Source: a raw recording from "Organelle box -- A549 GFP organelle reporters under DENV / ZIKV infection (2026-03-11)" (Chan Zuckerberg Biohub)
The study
Live A549 human lung adenocarcinoma cells, each well carrying one GFP-tagged organelle marker, were imaged in 3D every 6 h on a spinning-disk confocal: two uninfected wells, one with dengue virus and one with Zika virus. For this marker there are 9 dengue fields (C1), 9 Zika fields (D1) and 18 uninfected fields (A1, B1).

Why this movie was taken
It is one dengue field (well C1) in a collection made to follow organelle reporters under infection; it was not chosen for what it shows. Left: GFP-tagged MAP1LC3B, a marker for autophagosomes, as a maximum projection that may not span the whole cell depth, shown with gamma 0.7 and fixed contrast; the brightest parts can saturate. Right: label-free phase of the same field, one plane. Four frames, at 0, 6, 12 and 18 h after the first; filming began a few hours after virus was added, exact delay and dose not given. 0.353 µm per pixel; fluorescence is reduced in size. No channel reports which cells are infected. Cells can move, divide or detach unseen between frames. Bleaching, drift and focus are uncorrected. Fields of one well may overlap and are not independent replicates.

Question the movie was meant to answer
Do the amount and distribution of the MAP1LC3B signal, and cell shape and number, change over 18 h in a dengue-exposed well, and how does this compare with uninfected and Zika wells?

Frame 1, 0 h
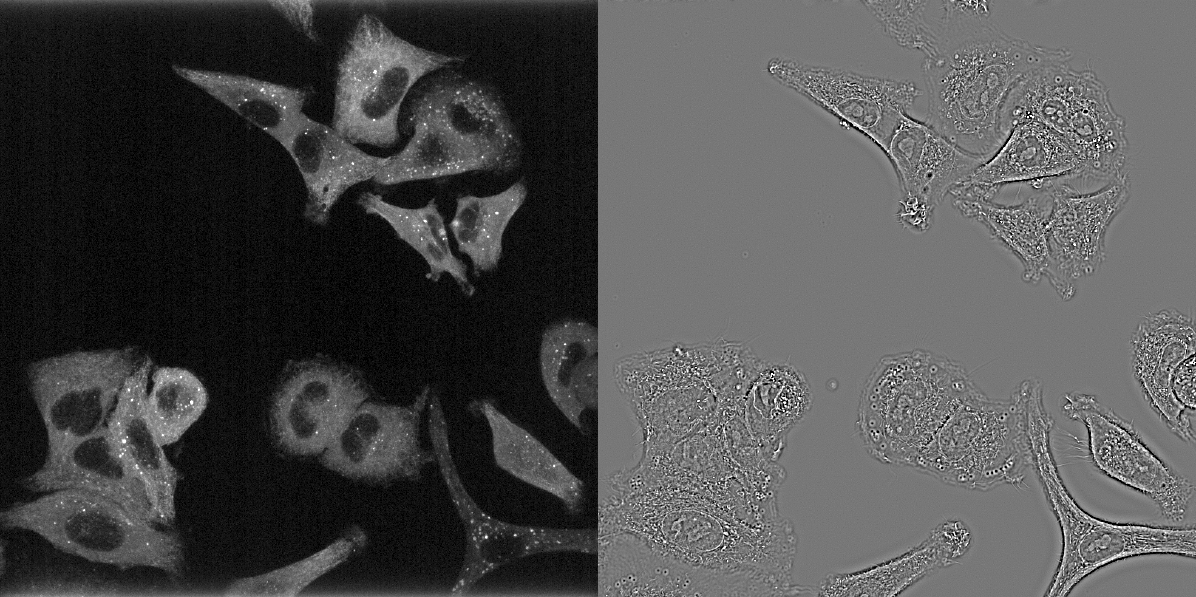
These A549 lung epithelial cells carry GFP-tagged LC3B, which exists in two pools. One is soluble in the cytosol; the other is attached to phosphatidylethanolamine on growing autophagosome membranes, where it helps enclose cargo before fusion with lysosomes. Because acidic lysosomes dim GFP and degrade the LC3 trapped inside, puncta reflect the balance between formation and clearance, not flux itself. Dengue virus replicates on remodelled ER membranes, and in other work it induces autophagy, including breakdown of lipid droplets [PMC3185800], while its protease cleaves the ER-phagy receptor FAM134B [PMC7670425]. The experiment asks whether that disturbs LC3B and cell survival.

At this first time point, a few hours after virus addition, most LC3B is still soluble: it fills the cytoplasm diffusely and is lower in the nuclei. Autophagy is nevertheless running, unevenly between neighbours. Most cells hold scattered puncta, probably autophagosomes, at about 18 per 1000 µm² of cell area. Two cells hold about twice that: a thin, branched cell with a dim cytosol, and a broad, probably binucleate cell in the upper island, whose puncta crowd between and around its nuclei. The cells form small, sparse islands, mostly spread and attached; one compact cell is much brighter than its neighbours, and there is no widespread cell damage. Uninfected fields start with a similar density and also contain puncta-rich, binucleate cells, so basal autophagy could explain these differences, and nothing here identifies infected cells.

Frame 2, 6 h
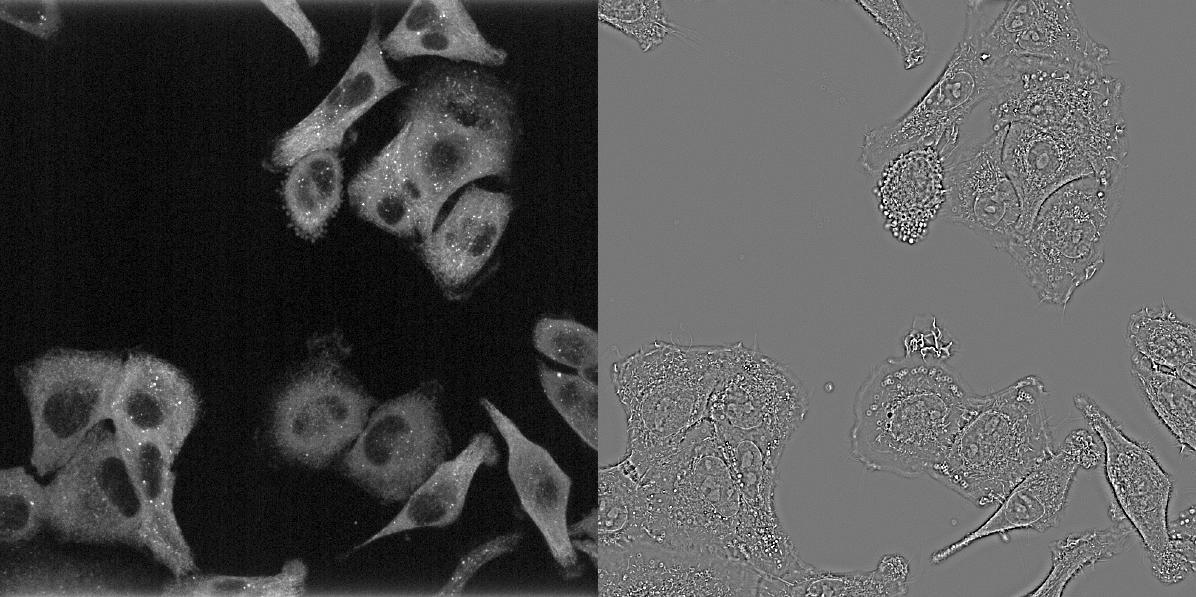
Over these 6 h the cells mainly moved and reshaped, while visible autophagosomes thinned out. LC3B stayed largely cytosolic, and puncta fell from about 18 to 14 per 1000 µm² of cell area. The broad binucleate cell lost roughly half its density, so it stands out less from its neighbours, and the two central cells thinned similarly. Clearance probably outran formation for a while, perhaps as cells recovered from handling, although focus could contribute. The uninfected and Zika fields examined dipped over the same interval, so the dip is not specific to dengue.

The upper island has rearranged, as is usual for motile A549 cells at low density. In the lower-left island, the compact, bright cell has probably flattened into the spread cell now in its place, which is still brighter than its neighbours; that argues that it was not dying. The branched cell has mostly left the field: a dim, thin arm studded with puncta at the lower edge is probably part of it.

One compact cell in the upper group is now covered in small blebs, probably where actomyosin contraction pushes membrane off a weakened cortex. It keeps its cytosolic LC3B and dark nuclear regions, so its membrane is probably still intact. Early apoptosis, detachment or respreading after division could all explain it, and one such cell cannot be attributed to dengue.

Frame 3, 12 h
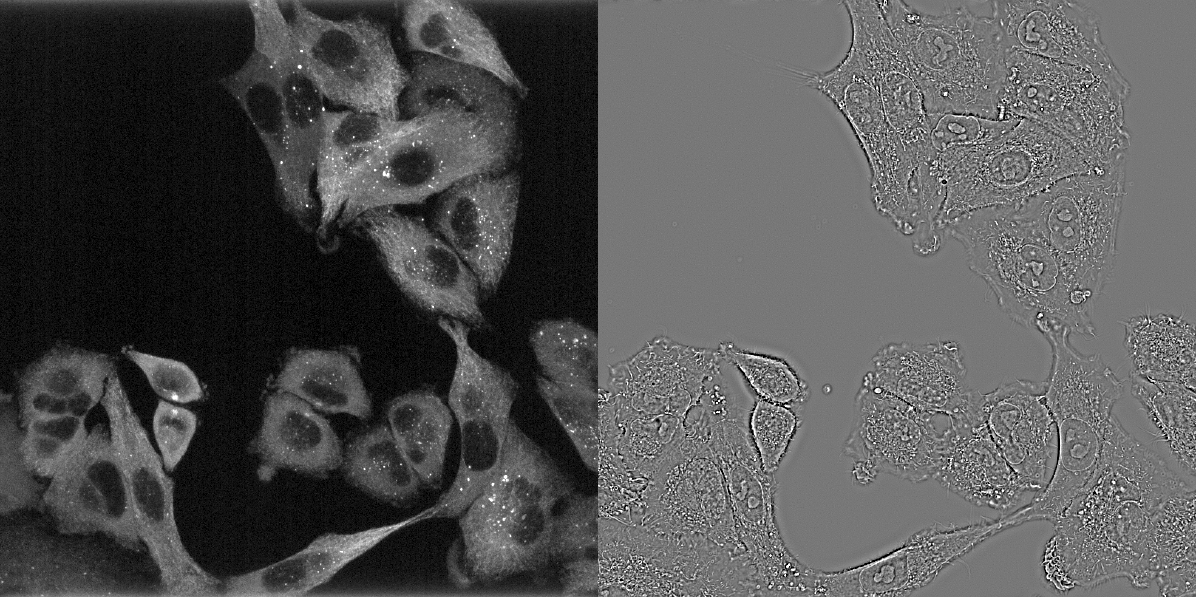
Autophagosomes are now redistributed between cells rather than rising everywhere. Puncta density over the whole field is unchanged from 6 h, at about 13 per 1000 µm², but bright puncta are more frequent, from about 2.6 to 3.5. They gain in a subset of cells: beside nuclei in parts of the upper island, in the cells at the right edge, which already held some, and in the central group, where density has about tripled. The broad binucleate cell has gone the other way, to about half its 6 h density. A broad cell at lower right, whose 6 h identity is unclear, has large puncta lying among a cluster of dense granules, perhaps late endosomes or lysosomes. More formation, slower lysosomal clearance, or clustering and fusion of vesicles could enlarge puncta; focus could contribute. Dengue could cause this, but so could basal stress or crowding.

The cells are also proliferating. Where two broad cells lay in the central group, there are now two pairs of smaller ones, probably daughters of unseen divisions; in other cells autophagosome numbers are low during mitosis [PMC7138195], so some of the gain there may be recovery afterwards. Two compact, bright cells touch beside the lower-left island, in the place of the bright spread cell, and are probably its daughters. The blebbing cell is no longer recognisable; with no remnant visible, it may have respread or detached. Most cells remain spread, so widespread death is not evident.

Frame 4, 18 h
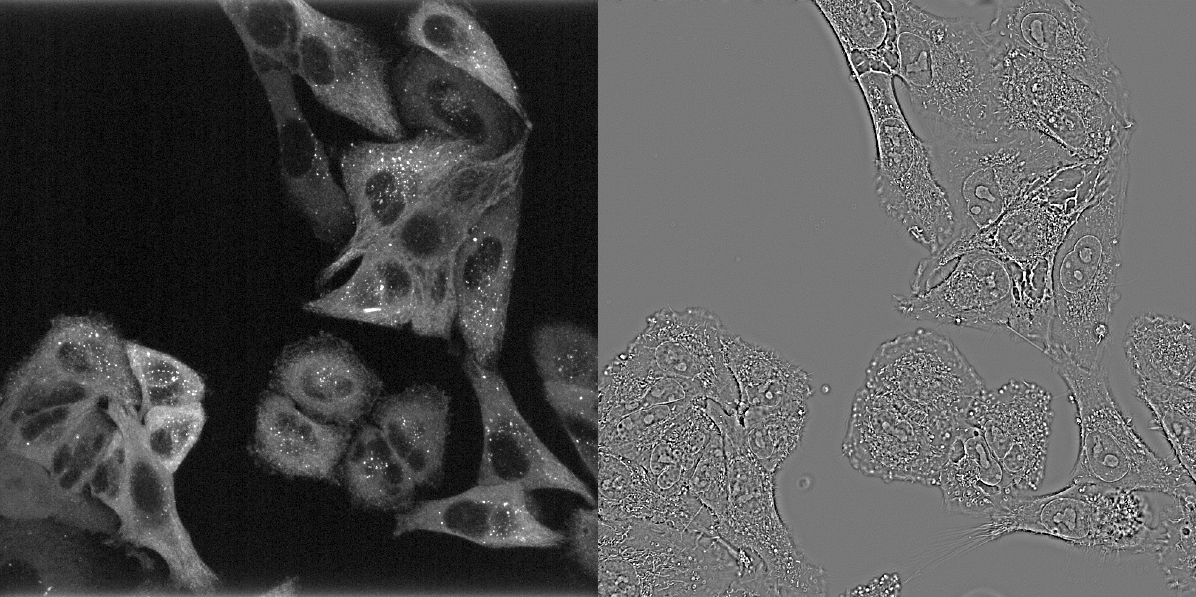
Crowding of LC3B puncta near nuclei has now spread to more islands, though not to every cell. One upper-island cell has dozens of puncta beside and over its nucleus, and its lower-right neighbour holds many too. All four central cells, the top cell of the lower-left island and the bright pair now also carry clusters near or over their nuclei. The whole-field density has barely moved, at about 14 per 1000 µm², while bright puncta rose to about 4.7. That fits puncta growing or gathering near the nucleus, where late autophagosomes are carried to meet lysosomes [PMC4906411], more than a general rise in number. The broad binucleate cell stays sparse. A lower cell of the upper island contains a bright rod about 7 µm long, perhaps an elongated LC3B-positive compartment, an aggregate or a vesicle that moved during imaging.

The compact pair beside the lower-left island has flattened and joined it, supporting recent division. The central cells remain together and spread, their free edges beaded with small blebs, as also seen on an uninfected island. In the upper island a cell lies over its neighbours, with thin ridged strands, so I cannot follow every cell's puncta. The long cell spanning the lower gap has probably pulled its body toward the right-hand group, leaving trailing retraction fibres; dense granules are packed beside its nucleus with LC3B puncta among and around them, perhaps lysosomes or other vesicles.

By 18 h cells remain attached, without widespread death. Puncta-rich cells also occur in the uninfected fields, so these cells alone do not implicate dengue.

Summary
LC3B cycles between a soluble cytosolic pool and a lipid-anchored pool on autophagosomes, and its puncta reflect the balance of formation and clearance. At 0 h most LC3B in these A549 cells was cytosolic, with scattered puncta that were densest in a thin, branched cell and a broad, probably binucleate one. By 6 h the cells had moved and reshaped, puncta had thinned, and the branched cell had mostly left the field; one cell was blebbing, and its fate was not seen. By 12 h bright puncta were more frequent in a subset of cells, while the broad binucleate cell had lost most of its own. By 18 h clusters near nuclei had appeared in several islands. Autophagosomes probably enlarged or gathered in those cells, through faster formation, slower clearance or transport, although focus and cell thickness may contribute.

Meanwhile the population apparently grew. The two central cells of 6 h were four by 12 h, and a bright spread cell beside the lower-left island was replaced by a compact bright pair that had flattened by 18 h. The islands became more crowded, and no wave of rounding or death appeared.

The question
This movie answers the question partly. By an automatic count, puncta fell from about 18 per 1000 µm² of cell area at 0 h to 14 at 6 h, then stayed at 13 to 14. Bright puncta fell from 4.3 to 2.6, then rose to 3.5 and 4.7, so at 18 h they were near their starting density, without a general loss of the cytosolic pool. The distribution changed more than the amount, toward nuclei. Cell shape changed through migration, spreading and crowding. Cell-covered area rose from about a third to half of the field, though cells also crossed its edges.

Three uninfected fields from two wells, one Zika field and a second dengue field also dipped by 6 h. Bright puncta then recovered to or above their starting density in both dengue fields and the Zika field (4.3 to 4.9 at 18 h), but stayed lower in the uninfected fields (2.5 to 3.2). That is a hint, not an effect of dengue: infection is unmarked, each virus has one well, fields may overlap, brightness affects the count, and two of the three uninfected fields became more crowded. In other work dengue raised LC3-II in A549 cells at 36 to 48 h, mainly by blocking degradation [PMC8540618], so 18 h of filming may be early. The other uninfected and Zika fields still need counting per cell, with the well as the unit of replication.

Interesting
1. One lower cell of the upper island contains a bright rod, about 7 µm long, at 18 h. It could be an elongated LC3B-positive compartment, a GFP-LC3B aggregate or a vesicle moving during acquisition. It is clearly present, but its identity is very uncertain. Rapid z-stacks, p62 and LAMP1 staining, and a lipidation-deficient LC3B(G120A) reporter would separate these.

2. Cytosolic LC3B looks finely fibrous in some cells at every time point, and in uninfected cells, so this is not a response to dengue. LC3 was first found as a microtubule-associated protein, so some may lie along microtubules. The coarse strands in the upper island at 18 h are different: they follow ridges visible in phase and are probably folds of an overlapping cell. My confidence is low to moderate for microtubules and moderate for folds. Tubulin co-imaging and brief nocodazole treatment would test it.

3. One bright lineage may run through the whole movie: a compact bright cell at 0 h, a bright spread cell at 6 h, a bright pair at 12 h and the same pair, flattened and still bright, at 18 h. Roundness alone therefore does not explain the brightness; high reporter expression was probably inherited, and it can itself affect puncta. My confidence is moderate. Frequent imaging with lineage tracking, a cytosolic volume marker and endogenous LC3B staining would test this.

